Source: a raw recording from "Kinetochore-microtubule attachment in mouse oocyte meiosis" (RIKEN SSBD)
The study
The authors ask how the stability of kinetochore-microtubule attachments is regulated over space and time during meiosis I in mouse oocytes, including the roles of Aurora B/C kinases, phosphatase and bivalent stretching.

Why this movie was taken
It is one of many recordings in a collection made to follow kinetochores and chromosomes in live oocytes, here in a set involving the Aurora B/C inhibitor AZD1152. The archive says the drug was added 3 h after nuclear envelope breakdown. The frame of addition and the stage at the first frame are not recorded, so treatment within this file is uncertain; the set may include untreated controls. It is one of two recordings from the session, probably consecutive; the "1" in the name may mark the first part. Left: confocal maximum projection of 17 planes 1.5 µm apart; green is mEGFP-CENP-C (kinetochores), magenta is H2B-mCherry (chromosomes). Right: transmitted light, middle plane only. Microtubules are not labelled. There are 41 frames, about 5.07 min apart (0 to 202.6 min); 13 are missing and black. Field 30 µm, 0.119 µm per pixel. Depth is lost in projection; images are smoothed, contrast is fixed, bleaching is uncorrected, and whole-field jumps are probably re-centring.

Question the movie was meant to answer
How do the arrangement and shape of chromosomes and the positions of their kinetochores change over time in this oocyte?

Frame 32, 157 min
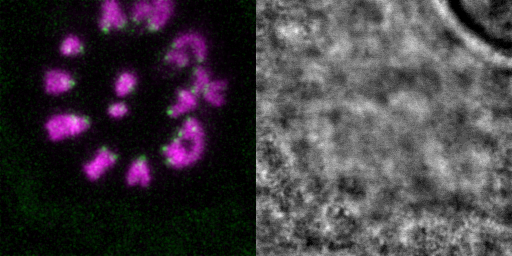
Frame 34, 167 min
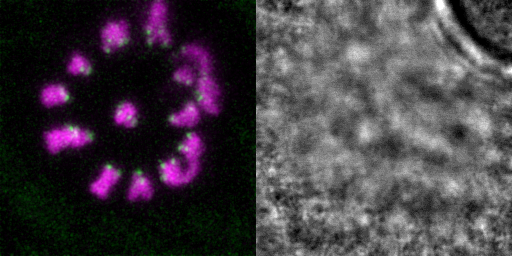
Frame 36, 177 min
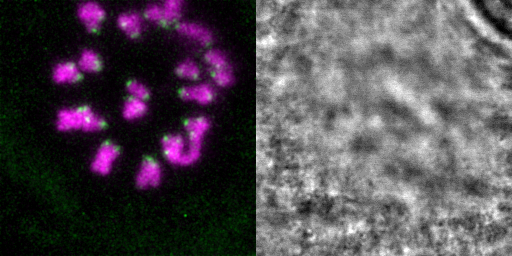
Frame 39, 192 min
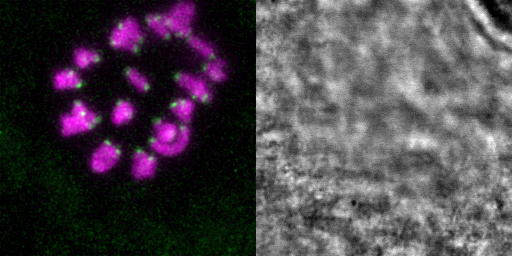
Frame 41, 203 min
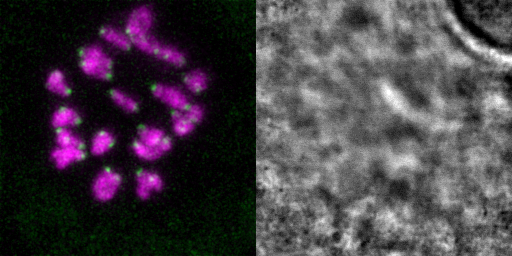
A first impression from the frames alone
The late switch to opposed kinetochores may be a spindle already seen end-on tipping into view, not bivalents newly bi-orienting. Seen: to about 177 min most CENP-C pairs look close together on hollow-facing ends of an open ring. By 192 min the ring has narrowed from about 21 to 18 µm along the slender rod's axis, the same direction in which opposed CENP-C spots appear on the rod, the elongated neighbour and the upper body. Established: down a spindle axis a prometaphase belt looks like a ring with kinetochores inward, and homologous kinetochores stacked in depth project close together. Inference: if the belt is a flat circle, that narrowing corresponds to roughly 30 degrees of tilt, which alone would project about half of any hidden axial separation. Some bivalents could therefore have been stretched in depth earlier than the notes allow. Against it, the lower two-spotted body stays near 1.5 µm, so real differences between bivalents may be mixed in.

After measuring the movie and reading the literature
Tipping versus true stretching cannot be fully separated
In this one mouse egg cell the chromosome ring looks narrower late in the movie, in the same direction as the paired kinetochores, but a flat projection of five traced chromosome pairs cannot tell how much of their apparent separation comes from tipping and how much from real turning or stretching.

The test that would settle this, fitting the belt plane and measuring kinetochore pairs in 3D, cannot be done: depth is lost in the maximum projection, and projection alone could produce the apparent switch. What follows concerns one oocyte and five of about 20 bivalents.

In mouse oocytes bivalents gather as a belt around the young spindle and are then stretched between the poles. Viewed down the spindle axis, a stretched bivalent hides its length. The first reader asked whether the late opposed kinetochores are only a belt tipping into view.

The narrowing is seen. Along the rod's axis the belt goes from 22.6 µm at 177 min to 17.3 at 197 and back to 19.1 at 203, in the direction in which rod and neighbour pairs point. It is partly one upper body moving in; without it the fall is 20.8 to 17.3 µm, and 11 tracked bodies contract to 0.87 (0.74-0.94). The 'opposed upper body' is probably two overlapping bivalents.

Some evidence suggests more than tilt. The rod's spots separate from 1.15 to 2.68 µm between 157 and 177 min, before most of the narrowing, and are furthest apart at 203 min, after the belt re-widens. The companion's separation falls as the belt narrows. With a tilt direction of 36 deg, two of three pairs change a component that rigid tilt should conserve.

I do not lean on that last test. Its direction came from the pairs themselves, and with 60 deg, inside the scatter of a check, the rod's component is nearly conserved and the neighbour's roughly so. The ring is also flatter at 122-137 min, roundest at 157 and flat again at 197; the rod looks shortest when the ring looks roundest, as a tilt passing through face-on would give. Without the mobile body the ring is already 0.88 at 177 min, and constant 3D lengths then fit roughly.

All three other movies show ring-like views with opposed pairs, but none isolates tilt. In L3 part 2, three of four measured rods lengthen clearly at constant ring ratio, so lengthening without narrowing occurs, possibly under drug. Here the drug was probably not yet added (inference).

The source paper could not be opened; the record does not report this. PMC12457643 already defines the plate in 3D, and PMC6063951 describes bivalent rotation. Nothing biological is left as new. My verdict is a mixture of tilt and real bivalent movement at about 50%, tilt alone at 30%; the interpretation cannot be decided from this file.

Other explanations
(a) Tilt alone of bivalents already separated in depth: about 30%. For: points just listed; from 177 min, leaving out the mobile body, implied 3D lengths are roughly constant (rod 4.1-5.8, neighbour 6.6-8.0, lower body 2.6-2.9 µm); neighbour (3.54 to 4.39) and second lower body (0.61 to 1.91) both grow from 177 to 187 min as narrowing begins. Against: rod is longest (3.43) at 203 min when the ring has re-widened; companion falls 2.40 to 1.78 µm as the ring narrows; with the full hull the implied rod length goes 7.9, 6.2, 4.7, 4.1, 5.8 µm and the neighbour's 6.6-10.4, implausibly long for one bivalent; rod volume argument favours a smaller earlier separation (dot about 2.4 µm deep, a check values), but assumes constant volume and ignores blur.
(b) New bi-orientation and stretching with little or no tilt: about 15%. For: one mobile body adds much of the narrowing; L3 shows lengthening at constant ratio. Against: coherent contraction and directional residuals.
(c) Mispaired spots or overlapping bodies as the main cause: about 5%. The upper body is a likely overlap; the neighbour is in a crowded region and its >4 µm pair may span two bodies; rod and companion cross at 167-172 min, their identity supported by area and brightness.
(d) Drug: the nucleus is last seen at 51 min, so 3 h after breakdown is about 235 min, after this file ends. AZD1152 probably absent (inference).

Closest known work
Nearest: PMC12457643 (passages opened; Kif11-haploinsufficient oocytes, same laboratory). It describes the prometaphase belt, stretching during spindle elongation and, citing Takenouchi 2024 (not opened), that bivalents moving to the inner region stretch earlier; it uses principal components of 3D chromosome positions to define plate and spindle axis. Same: belt to stretched bivalents, and the 3D remedy for tilt. Differs: no case of tilt mimicking bi-orientation in the passages seen.
PMC6063951 (passages opened): bivalents rotate relative to the spindle at 2-6 h after breakdown; separations measured in 3D. Differs: hybrid bivalent, meiotic drive.
PMC7253481 (passages opened): stable bipolar spindle at 3.4 +/- 1.3 h; no projection issue seen.
PMC7363986 (passages opened): timing of stretching and AZD only.
PMC12214816 (passages opened): 3D kymographs along the spindle axis; a different question.
Left as new: nothing biological; only the caution that this particular projection is ambiguous.

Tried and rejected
Fixed 30 deg tilt from hull width: not kept as a firm number, since one mobile body adds to it and the affine contraction is weaker.
Perpendicular-component test: downgraded, because its verdict changes between 36 and 60 deg assumed direction (a check and hand recalculation).
Implied 3D length: verdict depends on including the mobile body.
End-on rod by width: inconclusive, dot minor axis 1.62-1.71 against rod 1.48-1.64 µm, and the dot is itself elongated.
Matching this file to a part-2 movie: no secure match.
Automatic spots without pairing: too many background and bleed-through spots.
L3 rods were matched by eye across gaps; P2 at frame 8 (3.76 after 5.06 µm) is probably a mispairing.
Not run: 3D fit (no stack); hull without the mobile body before 177 min; a formal scan of tilt directions (no calls left).

